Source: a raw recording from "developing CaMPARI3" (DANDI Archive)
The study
CaMPARI is a fluorescent calcium sensor that violet light converts permanently from green to red while calcium is high. It also dims reversibly on binding calcium, so active neurons get darker, the opposite of GCaMP. Candidate variants and CaMPARI1 were expressed in mice with viral vectors and compared by two-photon imaging of living visual cortex.

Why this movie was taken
It is one of many such recordings. Mouse phpV11-4 (P60) expresses CaMPARI1 variant 11 after retro-orbital injection of a PHP.N-capsid virus. Imaged at 950 nm, 100 um deep by the recording's name, during visual stimulation (type and timing not stored). Left: fluorescence. Right: same area, fall below each pixel's 85th percentile in the clip, in noise units (1 black, 10 white), so dimming appears white. 150 frames, 0.4 s apart, 0 to 59.6 s, each averaging 12 raw frames; these are the last 1,800 of 9,640. A 172x172 px crop of a 512x512 field, enlarged 2-fold and smoothed; placed using the authors' traces, so not a random sample. Scale not recorded. Motion and bleaching are uncorrected; flickering mottle is noise, and movement, bleaching, stray light or vessel shadows can also show.

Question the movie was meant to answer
Does fluorescence from this variant change locally during visual stimulation, and if so where, when and for how long?

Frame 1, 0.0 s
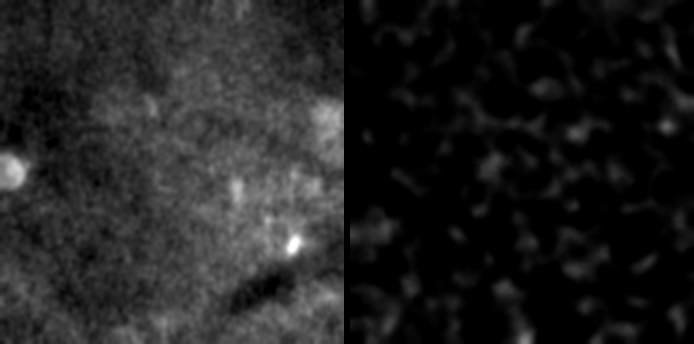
This is living mouse visual cortex, near the top of the tissue, where layer 1 probably gives way to layer 2. At this depth, dendrites, axons and synapses form a dense neuropil around scattered cell bodies. The virus has made cells produce CaMPARI1 variant 11, and the diffuse, grainy glow is probably sensor spread through many processes too fine to resolve. A round, bright body at one edge is probably a strongly expressing soma, while the small, intense spot could be a process, a bouton cluster or an autofluorescent deposit. The dark elongated gap beside it is probably a blood vessel, which contains no sensor.

When a visual neuron fires, voltage-gated channels admit calcium, and active synapses add more through NMDA receptors. Calcium binding dims this sensor, and pumps and buffers then let it recover, so a response should appear as a transient dark event confined to one cell or process. The experiment asks whether visual drive produces such events.

At this moment the cells show no clear calcium response: the dimming map holds only weak, scattered patches, none outlining a soma or dendrite, as expected from noise. The tissue looks near baseline, though stimulus timing is unknown and weak activity could be hidden.

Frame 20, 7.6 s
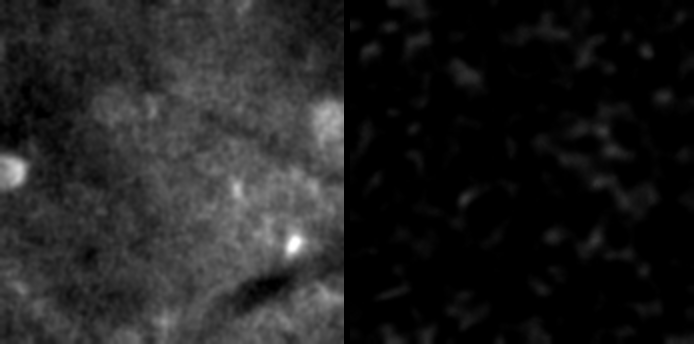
The second soma, at the edge opposite the first, dims weakly twice, but no neuron yet shows a clear calcium response. Its fluorescence is about 5% low until 0.8 s and again at 3.2 s, when the tissue as a whole is down only about 1%, and it recovers fully by 4.8 s; a short streak of neuropil near it dims at the same time. A few spikes could do this, but so could slight movement of a body cut off by the crop edge. The first soma keeps its fluorescence, and the other dimming patches appear in different places instead of persisting in one cell or process.

The rest of the change is shared by the whole tissue: dimming thins out until it almost vanishes at 5.2 s, then weak patches return by 7.6 s. Because this sensor brightens as calcium leaves it, a lull across the neuropil could do this. However, the sensor-free vessel region joins in, so stray light, perhaps from the visual stimulus, or slight tissue movement is at least as likely, although scattered neuropil fluorescence also reaches the vessel.

A thin dark line crossing the neuropil toward the second soma, probably a capillary, has become easier to see, consistent with a small shift in imaging plane.

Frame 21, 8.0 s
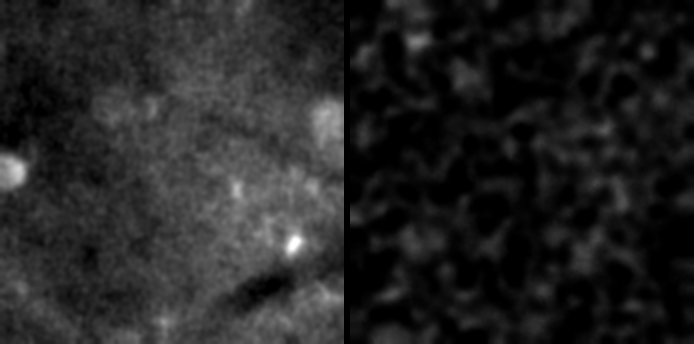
The neuropil as a whole dims slightly within 0.4 s, but no neuron shows a clear calcium response of its own. The dimming map goes from isolated patches to a faint mesh over nearly the whole area. The first soma keeps its fluorescence, while the second dims a little more than the tissue around it, too weakly to count as a response.

Calcium rising together in many fine axons and dendrites could produce this, since visual drive recruits many inputs at once and their unresolved signals blend. A small fall in collected light or a slight tissue shift would look much the same, and the change is no bigger than the swings already seen since the start, so it is weak evidence for a response.

The strongest local feature is a compact patch in the weakly fluorescent corner tissue beyond the faint rounded body, between the first soma and the opposite corner. A dendritic segment or out-of-focus cell taking in calcium could look like this, but no structure is visible there. One frame cannot separate brief activity from noise; real activity should hold its place and then recover.

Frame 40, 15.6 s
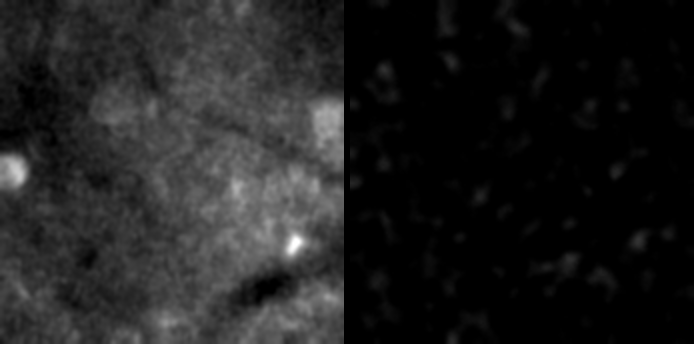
The neuropil dims a little further and then drifts back toward baseline, while the second soma stays dim for about 4 s, the first signal that may belong to one cell. The mesh is strongest at 8.4 s, when the tissue is down about 3%, and thins by 9.6 s to weak patches that are nearly gone by 14.4 s. Calcium being pumped out of many fine processes would do this, and a return of collected light or of the imaging plane fits equally well.

The second soma falls about 6% by 8.8 s, stays 4 to 6% down through 12.0 s and recovers between 12.4 and 13.6 s, although the field is only 1 to 2% down for most of that time. A few seconds is plausible for a burst of firing, with calcium entering the soma and then being cleared. However, the dimming is shallow and its extent varies over a body cut off by the crop edge, so slight movement could also contribute. The first soma shows no matching change.

The corner patch holds its place from 8.0 to about 9.2 s and then weakens with the mesh, so it could be brief activity in an unseen process, or noise in weakly fluorescent tissue.

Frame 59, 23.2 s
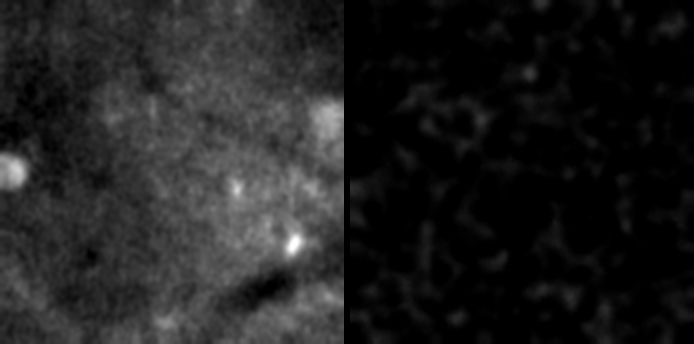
The neuropil swings twice between near-baseline and weak, widespread dimming, and neither bright soma shows a clear response. Dimming almost disappears at 18.0 s, returns as a mesh by 19.2 s, clears again by 22.0 s and is back at 23.2 s. Shared calcium entry across many fine processes could do this, but such field-wide reversals weaken my reading of the earlier slow fade as calcium clearance. Small movements or changes in collected light are likelier: the probable capillary, sharp at 22.0 s, blurs as the last dimming returns.

The only local candidate is a faint rounded body left of centre, probably a weakly expressing or out-of-focus soma. At 23.2 s it is less distinct, and a broken ring of dimming partly overlaps it. Active cytoplasm around a sensor-poor nucleus could look like this, but focus drift or noise could too. The second soma's earlier hint does not clearly recur.

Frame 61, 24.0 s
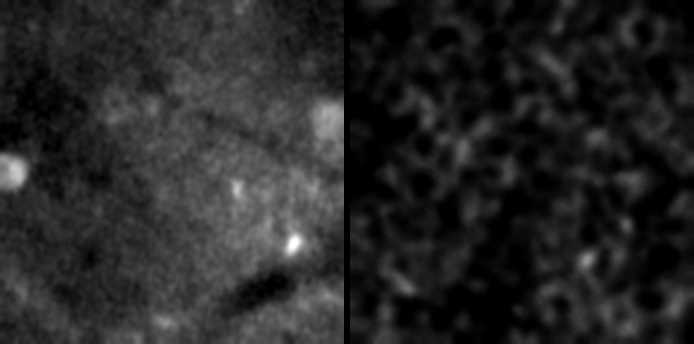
The neuropil as a whole dims again, more strongly than at 23.2 s, and neither bright soma shows a clear response of its own. The dimming deepens over two successive 0.4 s steps into a mesh across most of the tissue, so it builds rather than flickers. Calcium rising together in many fine axons and dendrites could do this, but so could a fall in collected light or tissue movement.

The best local candidate is a small patch of neuropil beside the probable vessel, which strengthens in place through 23.6 and 24.0 s. A dendritic segment or bouton cluster taking in calcium could look like this, but no process is visible there and the whole background is rising too.

The ring over the faint soma breaks into the mesh while that body stays visible, which weakens my reading of active cytoplasm. The probable capillary sharpens as dimming grows, the reverse of the last pairing, so its sharpness does not reliably predict dimming.

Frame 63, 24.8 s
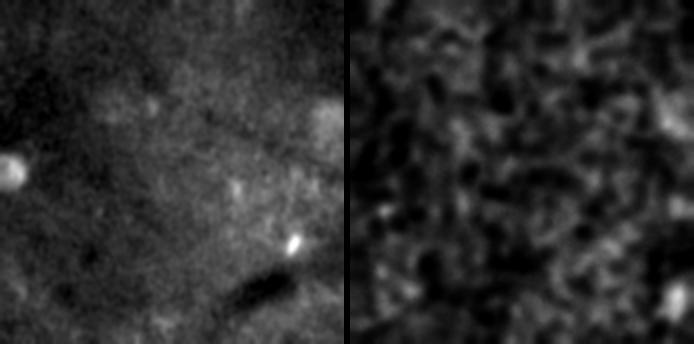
The second soma now gives the clearest sign so far of a calcium response in a single cell. It is down about 7% at 24.4 s and 9% at 24.8 s, against about 4% for the tissue as a whole, and the patch of dimming strengthens over much of its visible part. If the neuron is firing, calcium entering through voltage-gated channels and binding the sensor would produce this build-up within a second. The first soma loses only about 1%, arguing against a simple loss of light across the tissue, although the small intense spot dims about as much as the neuropil.

Two more patches strengthen near the same edge: a small one in the neuropil, and a stronger one in fluorescent tissue beyond the vessel, perhaps dendrites or an out-of-focus soma. Each briefly falls about as far as the soma does. Co-active cells could do this, but so could tissue tilting out of focus there, since the soma also blurs. Recovery in place would favour activity, though movement can reverse too.

The patch beside the vessel merges into a broader band of dimming, so it is now a weaker candidate for one process.

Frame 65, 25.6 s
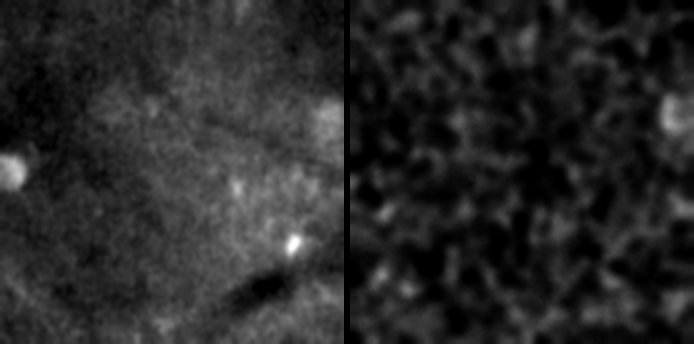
The second soma keeps its calcium signal while the tissue around it recovers, the best evidence so far for activity in one neuron. Dimming still covers most of its visible part at 25.2 s and forms a bright, incomplete ring by 25.6 s, so it has lasted over a second since 24.4 s. CaMPARI is generally kept out of the nucleus, so calcium in the surrounding cytoplasm could leave such a ring if firing continues or clearance is slow.

The neuropil mesh thins over the same two steps. The patch beyond the vessel fades steadily, and the small edge patch holds at 25.2 s before weakening. Their calcium could be falling sooner, or the tissue could be moving back into focus.

This separation weakens my suggestion that one tilt dimmed all three places. Sideways movement can also darken a cell's rim, but the first soma and the small intense spot show no matching rims. Local movement remains possible, and full recovery has yet to be seen.

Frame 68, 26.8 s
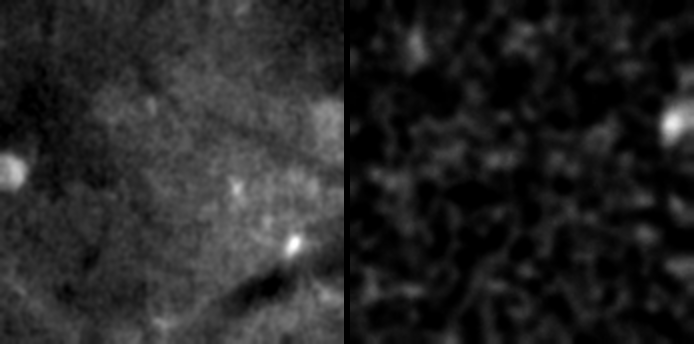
The second soma's calcium signal strengthens while the surrounding neuropil recovers, which makes continued firing in this neuron more likely. Its dimming grows from the ring at 25.6 s to a strong patch by 26.4 s and holds at 26.8 s, about 2.4 s after it began. Repeated spikes could do this if each adds calcium before pumps clear the last load, or if the sensor releases calcium slowly. The surrounding mesh thins by 26.8 s, and the first soma stays bright, so a general loss of light is unlikely.

The ring fills unevenly, strongest on the soma's inward, lower side, so my reading of a sensor-poor nucleus is now weaker. One-sided dimming also fits slight movement. The vessel gap looks darker and longer toward this same edge, where a new strip of dimming appears from 26.0 s, probably from the vessel shifting or changing focus rather than neural activity. The small neuropil patch nearby persists but weakens by 26.8 s.

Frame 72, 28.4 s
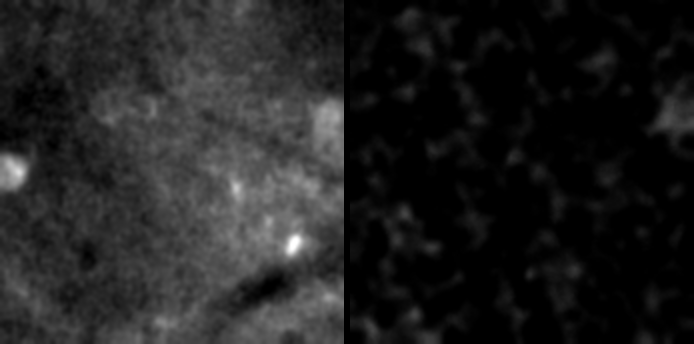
The second soma's calcium signal now declines, supplying part of the recovery that was missing. Its fluorescence is about 10% down at 26.8 s, 9% at 27.6 s and still about 6% at 28.4 s, when the tissue as a whole is down only 1%. The cell has therefore recovered less than half of its loss in 1.6 s, although the dimming map, which suppresses weak values, makes the fall look steeper. The episode has already lasted about 4 s. Such a gradual return is plausible if firing slows rather than stops, if pumps clear the cytoplasm slowly, or if the sensor is slow to release calcium; CaMPARI1 is known for slow calcium unbinding (PMC6202339).

Most of the soma's early recovery is its own, since it brightens relative to its surroundings by 27.6 s. The mesh then thins too, so the last part may be shared. Movement is not excluded: the soma sharpens, and the strip of dimming by the vessel fades as the vessel's far end becomes less dark. The remaining dimming spreads evenly over the soma, with no ring.

A short streak below the faint soma persists from 27.2 to 28.0 s, then disappears; it could be a brief response in one process, or noise.

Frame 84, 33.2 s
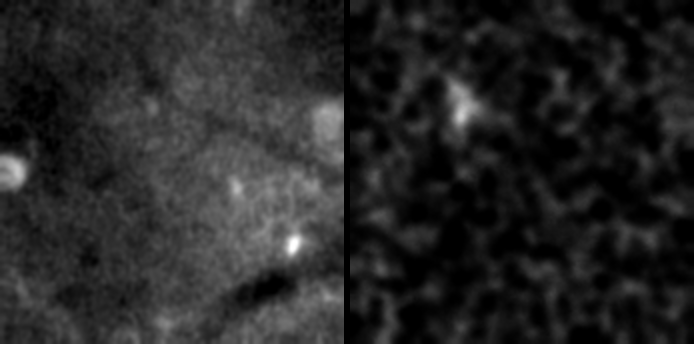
The faint soma now gives the second good candidate for calcium entry into one neuron. Its site is free of dimming at 31.2 s; its fluorescence then falls about 4% by 31.6 s, 6% by 32.0 s and 9% by 33.2 s, and the patch strengthens in place as the body itself fades into the neuropil. Such a build-up over about 2 s fits repeated spikes adding calcium faster than pumps remove it. The patch is elongated, so a dendrite crossing this spot could contribute.

The second soma completes its recovery: it is still about 6% down at 29.2 s and back at baseline by 30.8 s, making that episode about 6 s long. It is quiet as the faint soma begins to respond, but dims again by about 6% at 33.2 s, more than twice the fall of the tissue as a whole, so the two cells' activity may overlap.

Focus drift is the main rival. The neuropil dims broadly after 31.6 s, and the first soma now shows a darker interior, perhaps its nucleus coming into the plane. The faint soma's patch far exceeds that background, but recovery in place is still needed.

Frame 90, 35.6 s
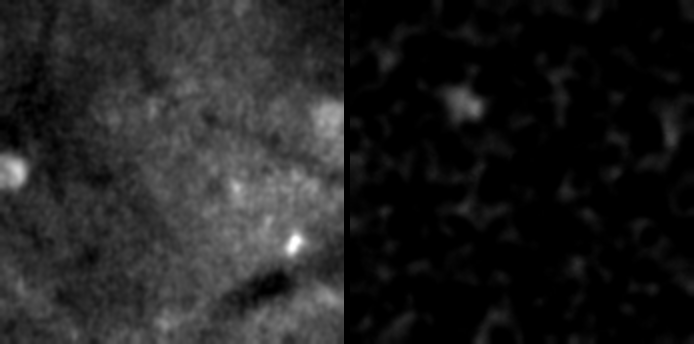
The faint soma's calcium signal peaks and then recovers about half-way, so most of a full response has now been seen in this neuron. Its dimming intensifies through 33.6 s and holds at about 11% from 34.0 to 34.8 s, then eases to 9% by 35.2 s and 6% by 35.6 s. A rise of over 2 s and a quicker fall fit spikes that keep loading calcium until firing slows and pumps gain the upper hand.

The patch becomes a compact oval, which favours a cell body over a crossing dendrite. A short side extension at 34.4 and 34.8 s could be a proximal dendrite, or noise.

The surrounding neuropil is already recovering by 34.4 s while the cell stays near its peak, which weakens focus drift as an explanation. The later decline coincides with field-wide clearing, so some of that recovery may be shared.

The second soma stays 4 to 7% down from 33.2 to 35.6 s, against 1 to 3% for the tissue, so it may be weakly active while the faint soma is at its peak.

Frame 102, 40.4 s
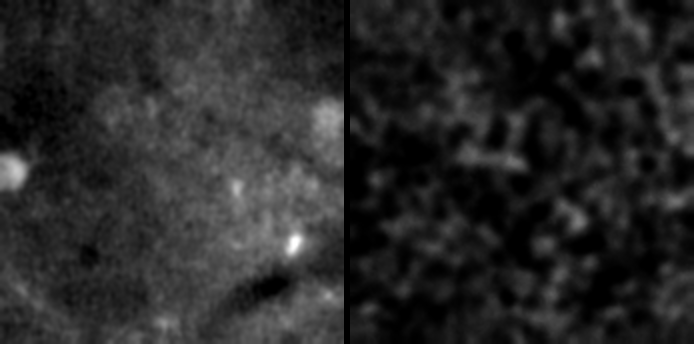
The faint soma completes its recovery, giving this neuron a full calcium response of about 5 s. Its remnant breaks into weak fragments by 36.4 s and is essentially gone by 37.2 s, and its rounded body becomes visible again by 38.8 s. Return in place fits the end of a burst, with pumps clearing the last calcium and the sensor releasing what it held. The weak dimming over the second soma also disappears by 36.4 s.

The whole tissue then rests near baseline until 38.8 s, so the last stage of recovery may be partly shared. By 40.4 s the neuropil dims broadly, from a faint mesh at 39.6 s to a loss of about 3%. Widespread synaptic input could do this, but less collected light or movement is at least as likely. The second soma dims more than twice as far, by about 7%, so it may be weakly active again, though it falls in step with the field. The faint soma shows no clear second response. A short streak below it is stronger than the mesh, but is not yet a convincing process.

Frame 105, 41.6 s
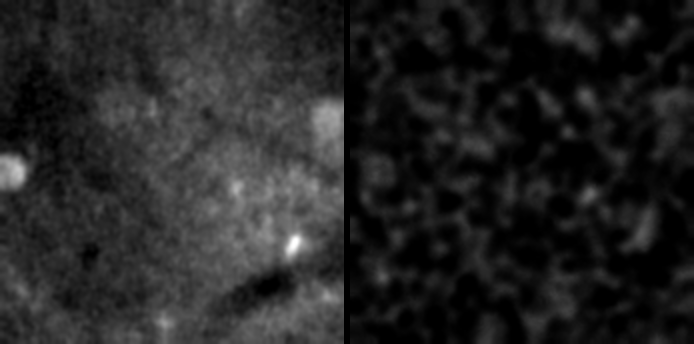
The neuropil recovers slightly, and no neuron clearly starts a new calcium response. The mesh of dimming seen at 40.4 s thins by 41.2 s, which could mean calcium leaving many fine processes, but the weak depth and repeated reversals still favour movement or a change in collected light. The streak below the faint soma weakens at 40.8 s and has broken up by 41.2 s, so it was a very brief response in one process at most, and more likely noise. The faint soma stays visible and mostly quiet.

The second soma recovers only partly, from about 7% down at 40.8 s to 5% at 41.6 s, twice the loss of the tissue around it. That is roughly half to two-thirds of its loss in the earlier episode, so weak continued firing is possible, but the dimming is spread thinly and follows the field.

The most distinct new feature is a slanted strip along the small intense spot, faint at 41.2 s and clearer by 41.6 s. A process taking in calcium could do this, but the first soma's inner edge also dims weakly. Dimming at the margins of two bright objects suggests a slight tissue shift, since small displacements show most at steep edges.

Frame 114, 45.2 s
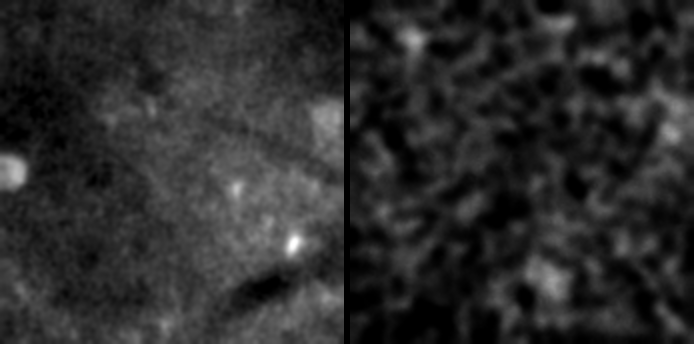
The second soma lets its weak dimming go and may then start another calcium response, but the whole tissue dims with it. It is still about 6% down at 42.4 s, recovers to 2% by 44.0 s, and falls again to 9% by 45.2 s while the field loses about 4%. A small spot of dimming on its inward, lower side is faint at 44.0 s, clear at 44.8 s and joined by dimming over more of the soma at 45.2 s. The earlier episode was also strongest on that side, so renewed firing with calcium entry is plausible, as is slight movement.

The neuropil first clears almost completely by 44.0 s, then dims broadly by 45.2 s. The probable capillary is sharper than at 41.6 s and the first soma's interior darkens again, favouring a shift of plane over shared synaptic input. A patch in the neuropil off the vessel's inner end also grows and exceeds the background, perhaps a dendrite or an unresolved soma.

The weakly fluorescent corner tissue gives the strongest local dimming outside the somata: one small focus appears by 42.4 s, outlasts the clearing and weakens by 44.4 s, exceeding the usual noise there. Dimming then shifts to a neighbouring focus, the site already seen at 8.0 s. Two fine processes active in turn could do this, but no cell is visible and tissue movement is possible. The faint soma's lower edge dims briefly, around 42.4 to 42.8 s. The strip along the intense spot is gone by 42.8 s.

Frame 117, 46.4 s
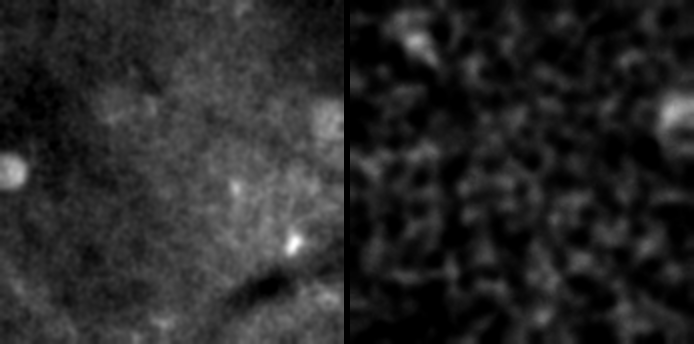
The second soma now appears to enter another calcium response, because it stays dim while the rest of the tissue recovers. Its dimming spreads from the small spot to most of the visible cell by 45.6 s, when it is about 10% down, and remains 9% down at 46.4 s as the field recovers from 4% to 3%. Renewed firing, with calcium entering as fast as pumps remove it, would produce this build-up and hold.

The dimming is now strongest on the upper part and curves down the inward side, no longer on the lower side, so my argument from a repeated position is weaker. Uneven calcium or a sensor-poor nucleus could give this shape, but so could movement: the probable capillary fades and the first soma's dark interior fills in. The first soma shows no comparable dimming, however.

The neuropil patch off the vessel's inner end weakens from 46.0 s and nearly merges with background by 46.4 s, compatible with brief activity or the shared recovery. A second round patch, in the neuropil well below the faint soma, flashes up at 45.6 s and weakens at 46.0 s, too briefly to tell from noise. The corner tissue stays dim at the focus seen at 8.0 s, which favours one fixed structure over random noise, though its shape stretches and no cell is visible there.

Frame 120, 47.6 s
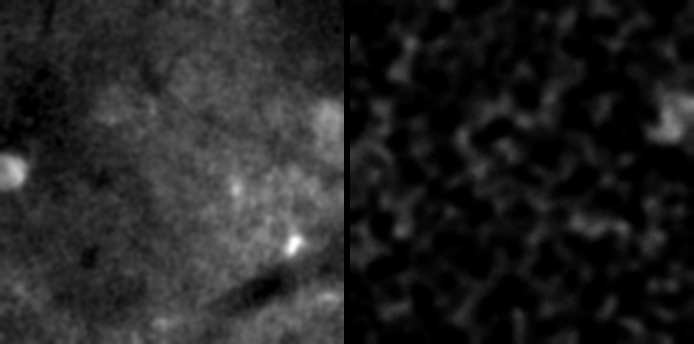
The second soma holds its calcium signal while the rest of the tissue continues to recover, so this second response has now lasted nearly 3 s since the first clear dimming at 44.8 s. Its fluorescence stays about 9% down from 46.8 to 47.6 s as the field eases to 2% down. Sustained firing, with calcium entry balancing the pumps, would explain this plateau, as would a sensor slow to release calcium.

The strongest dimming moves back to the cell's lower, inward side and looks less intense as it spreads. The imaging plane may shift slightly between 46.8 and 47.2 s, because a small dark spot in the neuropil, perhaps a capillary in cross-section that has been visible since the start, becomes more distinct. The soma's changing pattern may therefore reflect focus as much as calcium. Recovery in place is still needed.

The neuropil mesh continues to thin, and the corner patch shrinks to fragments. A short strip beside the intense spot stays in place from 47.2 to 47.6 s; it could be an active process, but also displacement.

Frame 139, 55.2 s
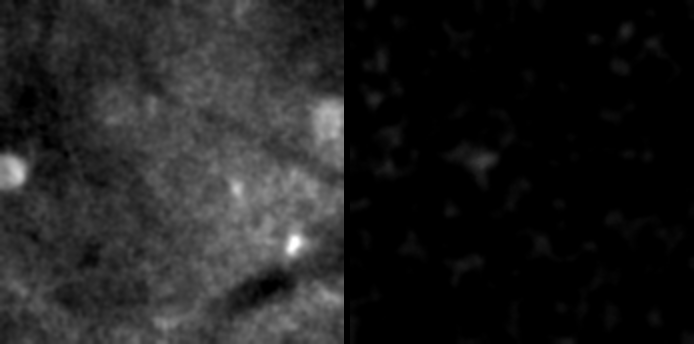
The second soma recovers from its second strong calcium response in steps, and is fully bright only by the end of this interval. Its fluorescence climbs from about 9% down at 47.6 s to 5% at 48.8 s, when the neuropil is nearly clear and the soma still stands out. It then hovers at 4 to 5% down to about 51 s, dims again to 6% near 52 s, and returns to baseline between 53.6 and 54.8 s. Slowing but continuing firing would explain this, with a small further burst near 52 s. The field stays only 1 to 2% down throughout, so the lingering loss is not simply shared, although the soma's later dip coincides with a slight field dip.

The faint soma may respond weakly around 50.0 s, when a patch covers its site and the body is less distinct, then reappears by 52.8 s. At about 6% this is half its earlier response, so focus drift is as likely.

The neuropil is almost at baseline by 55.2 s, yet one small patch below the faint soma persists in place from about 52.8 s. A dendritic segment or bouton cluster could be active there, though its dimming is weak.

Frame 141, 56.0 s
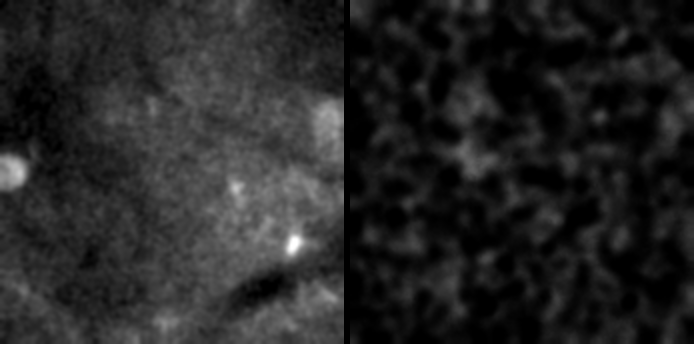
The whole neuropil dims again within 0.8 s, and the small patch below the faint soma strengthens as part of that change, so it is only a weak candidate for local activity. The patch grows in place by 55.6 s, while the surrounding tissue is still fairly quiet, and has been present for about 3 s. Calcium entering a dendritic segment or bouton cluster could do this, but its dimming is no deeper than ordinary neuropil of that size shows by chance, and its lead over the background narrows by 56.0 s as the mesh rises everywhere.

The faint soma may be starting to load calcium too: weak dimming appears over its site at 55.6 s, broadens to about 6% by 56.0 s, and the body fades into the neuropil. If both belong to one neuron, the patch could be its dendrite, but no connecting process is visible. The second soma also falls about 6% by 56.0 s, twice the loss of the tissue as a whole, so both cells could be responding together. Because they fall in step with the field, a focus shift or less collected light is at least as likely. The first soma shows no clear response.

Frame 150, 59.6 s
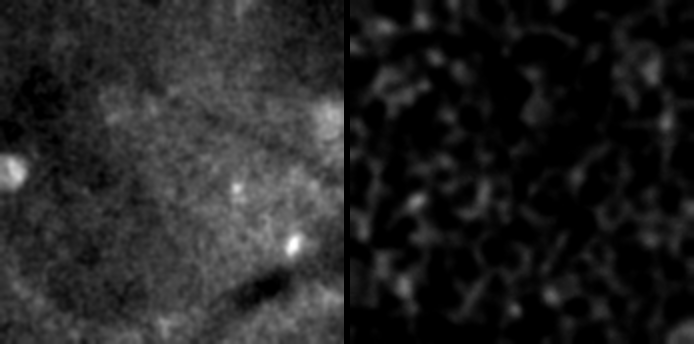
The second soma gives one more clear dip, while the faint soma does not go on to a full second response. The second soma is about 8% down at 56.4 s, three-quarters or more of its loss in the two strong episodes and almost three times that of the field. It recovers to 5% by 57.6 s and stays 4 to 5% down afterwards, although the field is back to about 1%. A burst of firing could do this, with some calcium lingering. Later the dimming thins to its inner edge, and the intense spot dims briefly at 58.4 s, so slight movement may contribute.

The weak dimming over the faint soma breaks up by 56.8 s as the neuropil mesh thins, and the body is distinct again by 58.4 s, so shared dimming explains most of it. The patch below it weakens with the field, leaving only fragments by 59.2 s, and is probably noise. A few new spots strengthen at 59.6 s, but recording ends before they could recover.

Overall, the faint soma (one episode) and the second soma (two strong episodes among several weaker dips) give the most convincing local responses. The second soma dims whenever the whole field does, so part of its signal may not be calcium. Without stimulus timing, none can be called visually driven.

